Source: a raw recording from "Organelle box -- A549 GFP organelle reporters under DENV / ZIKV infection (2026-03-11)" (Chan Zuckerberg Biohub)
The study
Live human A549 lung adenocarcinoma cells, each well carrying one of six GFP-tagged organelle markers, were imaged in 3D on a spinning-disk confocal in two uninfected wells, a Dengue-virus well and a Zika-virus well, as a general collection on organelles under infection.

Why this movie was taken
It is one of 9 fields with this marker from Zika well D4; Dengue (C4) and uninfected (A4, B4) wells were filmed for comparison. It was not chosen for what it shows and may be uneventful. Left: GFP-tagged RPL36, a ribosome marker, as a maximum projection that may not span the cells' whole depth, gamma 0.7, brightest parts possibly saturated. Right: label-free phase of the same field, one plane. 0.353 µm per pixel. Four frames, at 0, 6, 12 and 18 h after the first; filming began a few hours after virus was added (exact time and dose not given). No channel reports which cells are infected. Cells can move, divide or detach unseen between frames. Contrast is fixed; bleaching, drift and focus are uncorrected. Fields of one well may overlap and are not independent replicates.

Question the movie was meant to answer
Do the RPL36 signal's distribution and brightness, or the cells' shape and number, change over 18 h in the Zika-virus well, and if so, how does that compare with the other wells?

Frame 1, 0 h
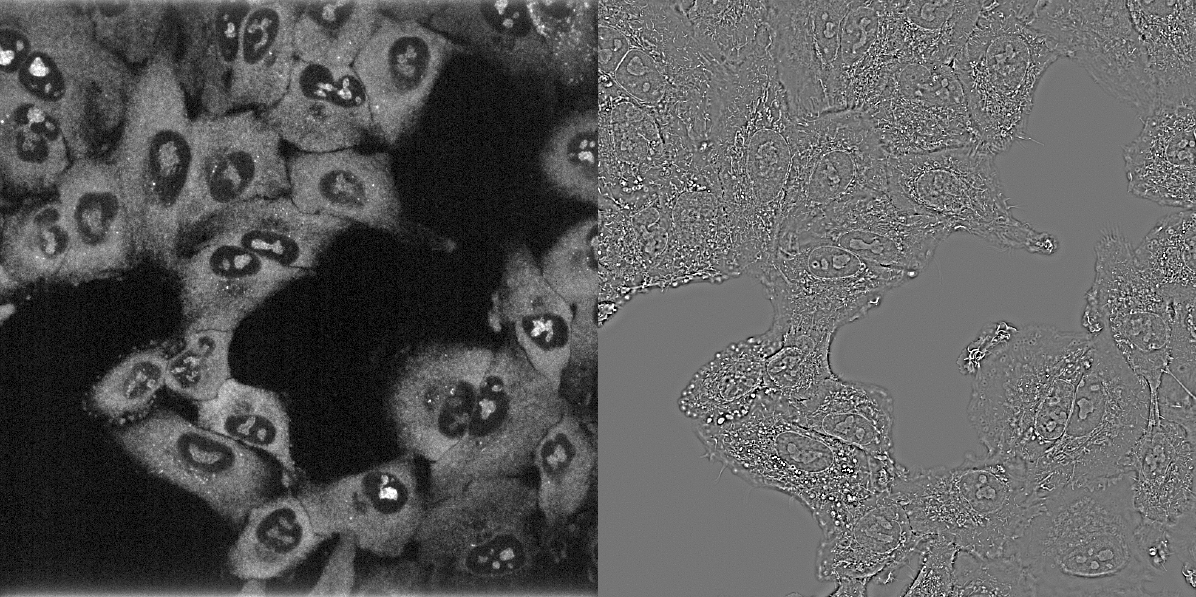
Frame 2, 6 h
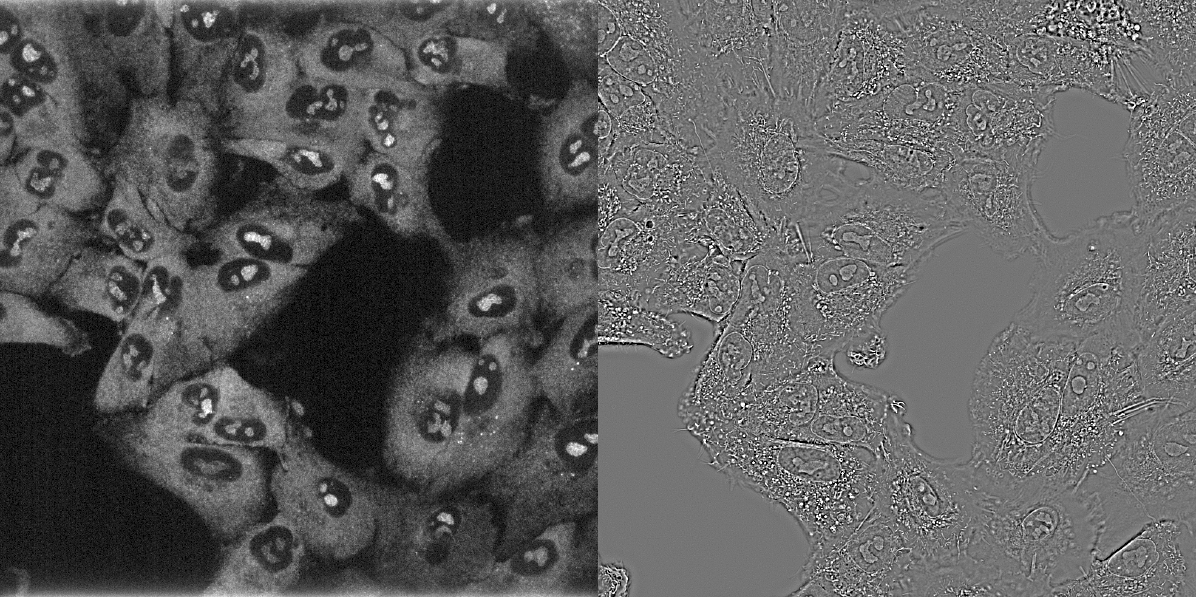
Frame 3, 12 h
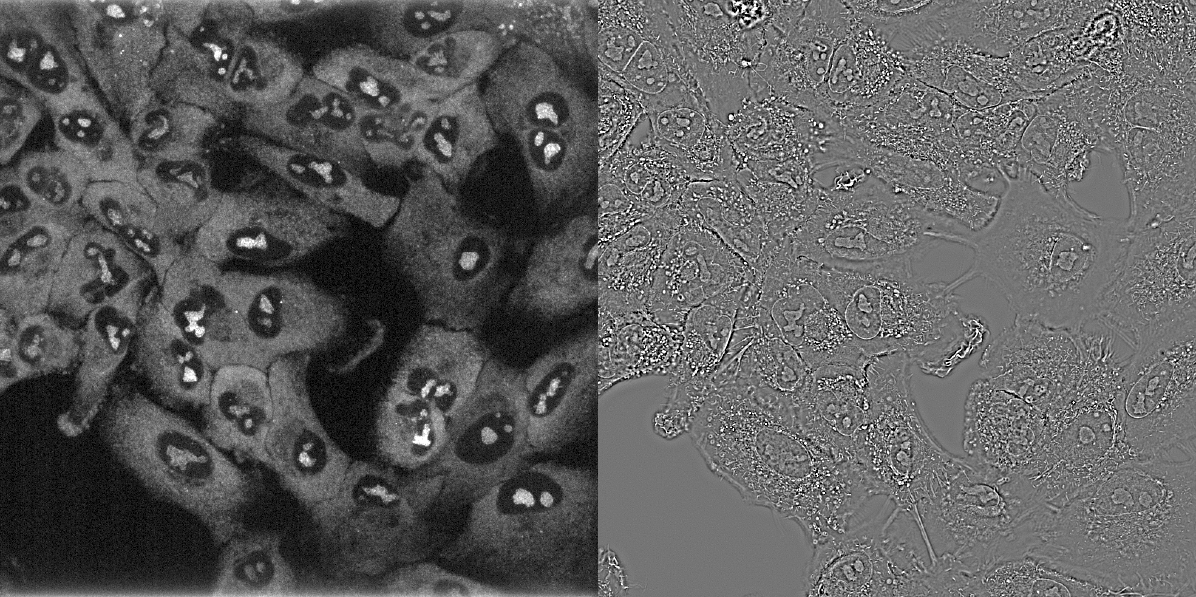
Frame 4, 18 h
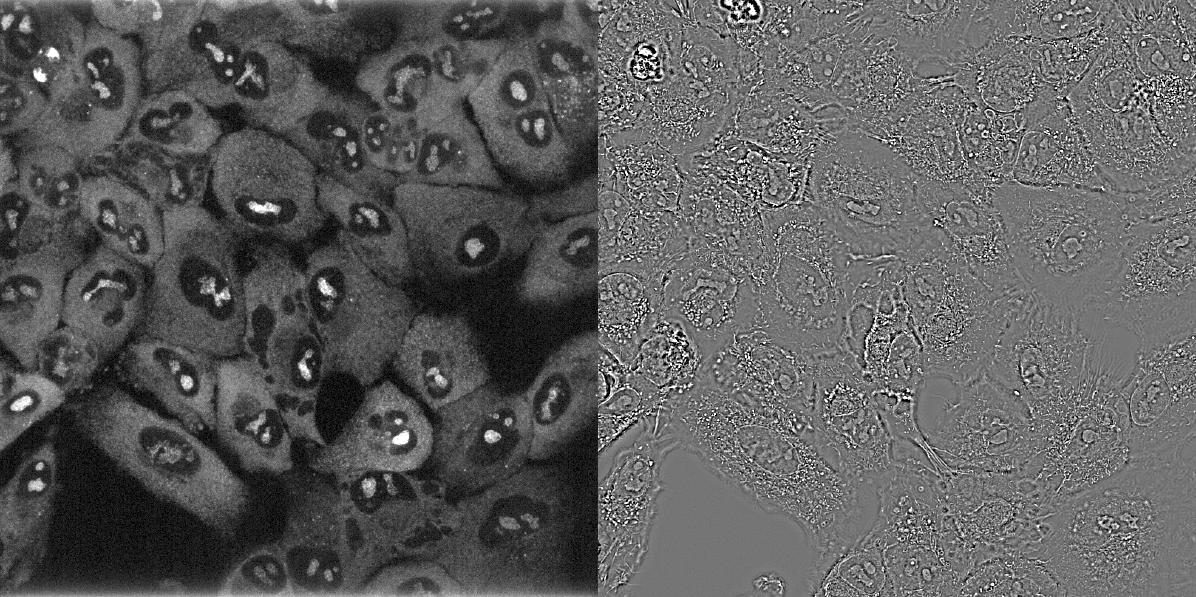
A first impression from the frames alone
Large RPL36-poor vacuoles appear within one 6 h interval in cells that keep bright, compact nucleoli. Seen: rounded and merged spaces with strong phase outlines fill two cells at 18 h. No comparable spaces are obvious at 12 h, yet the nuclei beside them still hold bright nucleoli. The spaces are brighter than the bare gap, so ribosome-containing cytoplasm probably lies above or below them. Known from other work: Zika can swell ER-derived vacuoles in a paraptosis-like death (PMC6971992). Inference: ribosome-bearing cytoplasm is displaced by swelling membrane before the nucleolus is visibly affected. Similar cells occur in another Zika field and a Dengue field but not clearly in two uninfected fields, so a shared flavivirus or stress response fits better than a Zika-specific one. The central cell sits where fronts meet, so compression, or medium trapped between overlapping cells, is a real alternative. Its identity at 12 h is uncertain.

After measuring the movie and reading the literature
Ribosome-poor bubbles fill some virus-well cells
By the last time point about 9 of roughly 170 lung cells in three fields from one Zika and one Dengue well clearly held large bubbles empty of ribosomes, against none of roughly 160 in three uninfected fields, while their nucleoli, where ribosomes are made, stayed about as bright as their neighbours'.

What cannot be tested here comes first. Nothing marks infected cells, no marker identifies the vacuole membrane, there is no z-stack, and each virus has one well.

Ribosomes fill the cytoplasm, so a large membrane-bound space should show as a hole in RPL36. At 18 h the central cell of this Zika field has such holes, outlined independently in phase. With gamma removed they read 0.061-0.084, between adjacent bare gap (0.028) and the cell's cytoplasm (0.13-0.18). The lower cell has similar GFP holes but faint phase outlines and is weaker. Neither had them at 12 h; the central cell's identity is probable, not certain.

Across the 18 h fields, clear vacuolated cells numbered 1 of ~55 here, 3 of ~61 in ZIKV_5 and 5 of ~54 in DENV_3, against 0 of ~162 in three uninfected fields (denominators). ZIKV_5 and DENV_3 show honeycombs around nuclei that were not in the same regions at 12 h. In 108 shuffled phase tiles, all seven 'definite' ones were infected-well 18 h tiles. The single uninfected 'possible' proved to be a bright cell with a halo.

Against this reading: blinding was partial; two of three uninfected fields were sparser (covered area 0.51 and 0.56, against 0.74-0.87 in infected fields), leaving one density-matched control field, un1_7, at 0.86; an automatic detector barely rose in the main movie and rose slightly in un2_2; and the ZIKV_5 group, like the central cell, borders gaps. Compression is unlikely for the DENV_3 honeycombs but open for single clefts. A maximum projection fills holes rather than making them, so it could hide vacuoles but hardly create those also outlined in phase.

Nucleoli of vacuolated cells are not consistently dimmer than their neighbours' (brightness percentiles 43-96; relative to local background 28-97), nor specially compact (solidity percentiles 11-92). So 'vacuoles without visible nucleolar loss' is seen; 'swelling before nucleolar damage' is untested.

Vacuolation is a known Zika effect, and Dengue exposure vacuolates monocytes. Zika disrupts nucleoli in neural cells, a mild contrast. The dataset has no paper. What remains new is small: ribosome exclusion with normal-brightness nucleoli in A549, in a Zika and a Dengue well.

Seen: late RPL36-poor, phase-outlined spaces in fields from both virus wells. Inferred: infection, ER origin and viral cause. Next: blind counts in all fields, z-stacks, and the LAMP1 wells of this experiment.

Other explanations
1) Well-level stress or something in the virus stock, not infection: about 25%. For: one well per virus, both affected. Against: patchy, late, a minority of cells. Not testable here.
2) Crowding, compression or medium trapped between overlapping cells: about 10%. For: the central cell sits where fronts meet; the ZIKV_5 group also borders open gaps; two uninfected fields are sparse. Against: many-walled honeycombs around nuclei in DENV_3 within a sheet; the equally crowded un1_7 has 0 of ~77. Stays open for the main movie's lower cell.
3) Endosomal, lysosomal or macropinocytic swelling instead of ER (a rival for the membrane source only): about 35%. For: large, clear, rounded and merging spaces. Against: only the precedent for ER in Zika. No marker decides.
4) Projection or focus artefact: under 3% for the clear cells. A maximum projection cannot create dark holes, only fill them, so vacuoles may be undercounted, and their grey level does not show whether they are enclosed; a z-range missing part of a cell could darken thin areas. Separate single-plane phase outlines the same spaces. Lobed nuclei and micronuclei mimic dark spots and were kept apart by nucleoli.

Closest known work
Nearest opened: PMC9555206 (opened): 217 of 247 (88%) Zika-infected neural progenitors vacuole-positive, vacuoles increasing by 72 h. Same: vacuolation with Zika. Differs: neural cells, infection identified.
PMC6971992 (opened): review reporting ER-derived vacuoles and paraptosis-like death with Zika by time-lapse and EM, sensitive to PI3K/Akt but not caspase inhibition.
PMC7508361 (opened): Zika in human myoblasts, caspase-independent vacuolation, EM at 48 h.
PMC8121593 (opened): Dengue-exposed blood monocytes vacuolate (82.5% against 24% mock at 24 h), linked to TNF-alpha.
PMC5709411 (opened): Zika disrupts nucleoli (NPM1) in neural cells; overexpressed Dengue capsid does too. A contrast with the normal-looking nucleoli here, in a different cell type and marker.
PMC9431523 (opened): Zika damage kinetics in A549 by impedance; no vacuole passage was returned.
PMC5470047 (Monel 2017): not opened, not in the open collection; known only as cited.
Left as new: RPL36 exclusion with normal-brightness nucleoli in A549, in a Zika and a Dengue well side by side. A small addition.

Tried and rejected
Detector run 1 gave no output. Run 2, phase-edged dark objects at 12 to 18 h: ZIKV_7 23 to 28 (area 4596 to 4154 px, down), ZIKV_5 7 to 20, DENV_3 15 to 43, un1_7 10 to 9, un2_2 2 to 8, un1_1 2 to 0. It also picks up gaps and nuclear lobes, so it does not confirm the main movie.
Shuffled scoring: one 'possible' tile in un1_7 and one in ZIKV_7. Enlarged, the first is not a vacuolated cell and the second stays weak; this second look was not blind.
Nucleolar dimming: not found; ratio percentiles 0.28-0.97. Nucleolar compactness: not supported (solidity percentiles 0.11-0.92).
My earlier statement that the honeycombs lie away from gaps was too broad: the ZIKV_5 group borders gaps.
Tile-level Fisher p 0.01 is not used, because tiles are not independent.

